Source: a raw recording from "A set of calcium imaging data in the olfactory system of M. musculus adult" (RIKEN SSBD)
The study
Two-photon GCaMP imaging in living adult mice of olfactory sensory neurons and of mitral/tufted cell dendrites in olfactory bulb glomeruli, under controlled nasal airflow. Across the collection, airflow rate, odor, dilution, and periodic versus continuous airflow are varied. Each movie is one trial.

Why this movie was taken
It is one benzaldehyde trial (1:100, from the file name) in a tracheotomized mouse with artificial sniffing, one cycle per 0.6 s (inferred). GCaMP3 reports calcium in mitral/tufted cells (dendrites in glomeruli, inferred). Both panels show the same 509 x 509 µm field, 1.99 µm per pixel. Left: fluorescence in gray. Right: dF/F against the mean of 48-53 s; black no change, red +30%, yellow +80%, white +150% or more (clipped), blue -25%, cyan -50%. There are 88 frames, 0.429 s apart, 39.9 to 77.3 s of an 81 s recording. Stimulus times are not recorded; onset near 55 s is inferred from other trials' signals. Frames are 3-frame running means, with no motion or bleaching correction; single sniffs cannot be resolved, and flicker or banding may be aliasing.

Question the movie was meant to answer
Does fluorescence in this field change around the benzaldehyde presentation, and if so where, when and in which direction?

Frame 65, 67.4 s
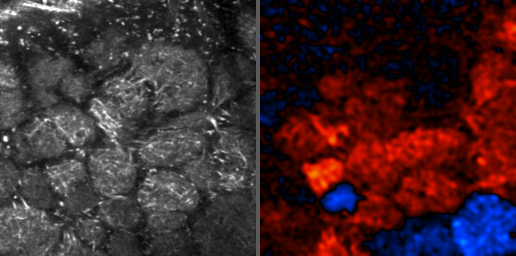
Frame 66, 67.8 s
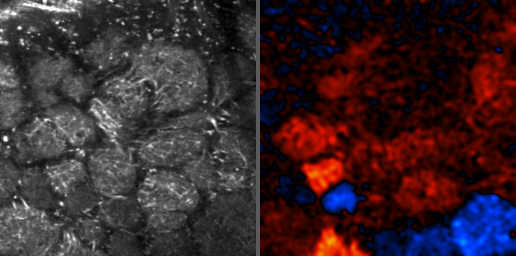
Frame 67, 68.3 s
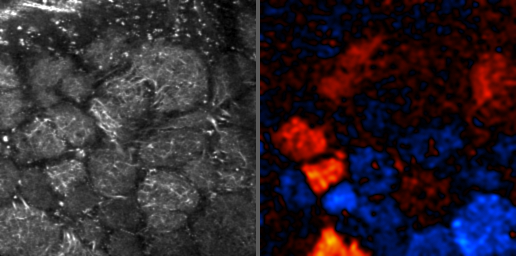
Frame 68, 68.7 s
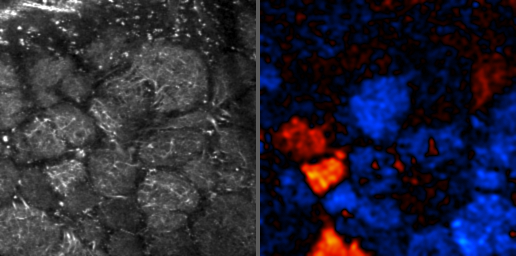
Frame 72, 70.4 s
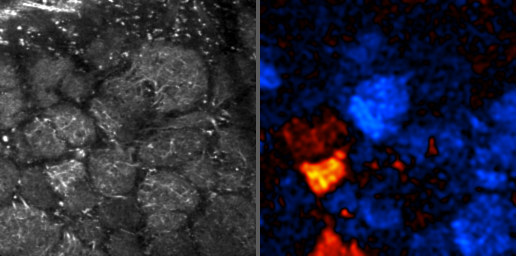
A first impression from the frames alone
One lobe gains calcium after the probable odor offset, while the rest of its ensemble collapses. Seen: the lobe holds about +35-40% at 65-68 s. As the oval, central and brightest small glomeruli lose their responses it climbs to about +43% (68.7 s), +55% (70.4 s) and about +65% (77.3 s), with no sign of decay at the end. Its post-odor level exceeds its odor-period level. Simple persistence of receptor input, slow calcium extrusion or GCaMP3 unbinding would give a decay. Inference: an offset-triggered, self-sustaining state may form in this glomerulus (external tufted recurrent excitation, or loss of inhibition from glomeruli that have just fallen silent), added to the end of its ON response. Late or rebound receptor input, or an afterresponse to air, is an alternative. The movie ends before the state ends.

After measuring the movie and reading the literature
One smell-processing spot brightens after the odor ends
When most other active spots in a mouse's smell-processing brain region went dark, probably because the odor ended, one spot instead rose above its own odor-period peak and was still bright when the film stopped about nine seconds later.

No repeat, blank trial, valve time, receptor signal or pharmacology was available, so cause and mechanism are untested, and everything below is one lobe in one trial.

What is seen is firm. A sharply bordered glomerular territory of about 5,200 µm² joins the odor response (+68%), settles near +49%, and from about 68.4 s, as the oval, central and bright small glomeruli fall below baseline, climbs to an average of +83% over the last four seconds. It exceeds even its first peak by a factor of 1.21. Of 8 hand-drawn regions active in the plateau, it alone ends above its plateau. Among 83 unselected active tiles, 7 end higher, 4 of them in the lobe and the other 3 by only 2-4 points. The tail is nearly flat, so "no decay" is right and "steady ramp" overstated.

Imaging does not produce it. Drift is at most 0.2 px, saturation negligible, non-responding tissue unchanged, and subtracting the full surrounding ring leaves the rise intact. The three-frame mean only smears timing by about half a second, and the excerpt hides how the event ends. A rising signal rules out passive calcium or indicator decay.

Other measurements narrow the interpretation. The small drop just before the rise is within the plateau's own fluctuations and vanishes on ring subtraction, so a separate second state is not demonstrated; one response that keeps growing would also fit. Seven of 16 regions gain after 68 s. The adjoining suppressed lobe recovers as much (47 versus 41 points), and a fit to it explains 86% of the lobe's late variance; if that recovery were wholly shared, the remainder would be below the plateau. The lobe's first two seconds are, however, twice as steep. The sniff alias is too attenuated to decide whether the late drive follows the airflow.

I favour renewed excitation within the bulb (about 0.45). Late receptor input comes next: glutamate reaching mitral/tufted tufts can itself rise slowly or outlast odor. Shared recovery follows. Decaying rises elsewhere at the same moment argue against one field-wide airflow effect.

The nearest paper opened, PMC4254087, reports mitral bursts over 100 s, which brief odor can trigger. Mitral off-responses and slow rises occur with 15-s odors, with none of the off-responses in external tufted cells (PMC4219419), which bears against a simple external-tufted account. What remains new is the combination: a territory already on that gains at probable offset. Two likely precedents, on persistent discharge and odor afterimages, could not be read, and the source paper was not found.

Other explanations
1. Late or rebound receptor input, lingering odor, or a receptor afterresponse: about 0.25. For: glutamate input to M/T tufts can be facilitating or decay slowly after odor and matches M/T calcium closely (PMC8059884). Against: exceeding the first peak needs more than clearance. Not excludable without axon imaging.

2. Shared recovery from a post-offset trough, or common release of inhibition, on top of persisting activity: about 0.17 as the whole story, likely a contributor. For: 7 of 16 regions gain over 5 points; the lower lobe gains 47 points to the end against 41 here (raw r = 0.93, detrended 0.52). Against: the lobe's first 2 s are twice as steep as the lower lobe's; 9 of 16 do not gain; the other six end between -8 and +21%, this one at +83%.

3. Spontaneous slow burst coinciding with offset: about 0.08. For: mitral cells burst spontaneously for over 100 s (PMC4254087). Against: maximum +4% in 15 s before odor; the timing fits offset.

4. General response to air or valve: about 0.03. The bottom-left striated region (+74% at 68.2 s, then +18%) and the left lobe of the pair (+33%, then about +4%) also rise at offset. Their decay argues against one shared airflow step; tuning could differ.

5. Artefact: about 0.02. The 3-frame running mean smears timing by about half a second but cannot make a 9-s rise. Scaling and black level cannot reverse the order of levels. Excerpting hides the end of the event. Out-of-focus light may cause the small drop, not the rise.

6. Passive GCaMP3 or calcium decay: excluded by the rise itself; it does not depend on the drop.

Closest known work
Nearest opened: PMC4254087 (passages). Mitral cells in anesthetized rats show bursts over 100 s, bistability is proposed, and a 2-s odor can trigger a prolonged burst of variable length; the authors link this to odor afterimages. Same: a long state outlasting odor. Differs: single-unit spikes in rat, bursts asynchronous between adjacent cells and triggered by exposure. Left as new here: one whole glomerular territory, already on during odor, gains further at probable offset while 7 of 7 other plateau-active regions end below their plateau.

PMC3761593, Patterson 2013, odor afterimage (tried, not in the open collection; title in reference lists), and Matsumoto 2009, odor-induced persistent discharge of mitral cells (title; not read). Either may contain this case.

PMC4219419 (opened, passages): with 15-s odor, mitral cells show slow rises and occasional off-responses; none in almost 1,000 external tufted cell-odor pairs. Differs: cell bodies; an ON response exceeding its own peak after odor was not described in the passages read.

PMC3578271 (opened, passages): juxtaglomerular OFF cells, tested with three durations; transient.

PMC8059884 (opened, passages): facilitating and slowly decaying glutamate input matches M/T calcium; supports the input rival.

PMC3610170 (opened, passages): M/T glomerular calcium; offset responses in awake mice may reflect sniff bursts. Here airflow is said to be controlled.

PMC12044044 (opened, passages): tufted-to-mitral excitation evokes bursts of about 1.5 s in slices, shorter than 9 s.

PMC6397952 (opened, passages): M/T cells signal concentration decrements on the scale of a sniff.

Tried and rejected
- Drift, repeated frames, saturation, gamma, black level: rejected.
- Spill-over as cause of the rise: rejected by ring subtraction. As cause of the small drop: not rejected, so my earlier two-component argument and the deconvolution of that drop are withdrawn.
- Passive persistence: rejected by the rise alone.
- Sniff-alias test: inconclusive; averaging leaves about a fifth of the signal.
- A response fully independent of its surroundings: not supported.
- First static-structure mask: contaminated with responsive tissue; repeated on non-responding pixels.
- 8-px blocks: lobe interior gains 0.26-0.45 over the plateau, left and top edges less.
- Patterson 2013: not in the open collection. A last search was refused, none left.

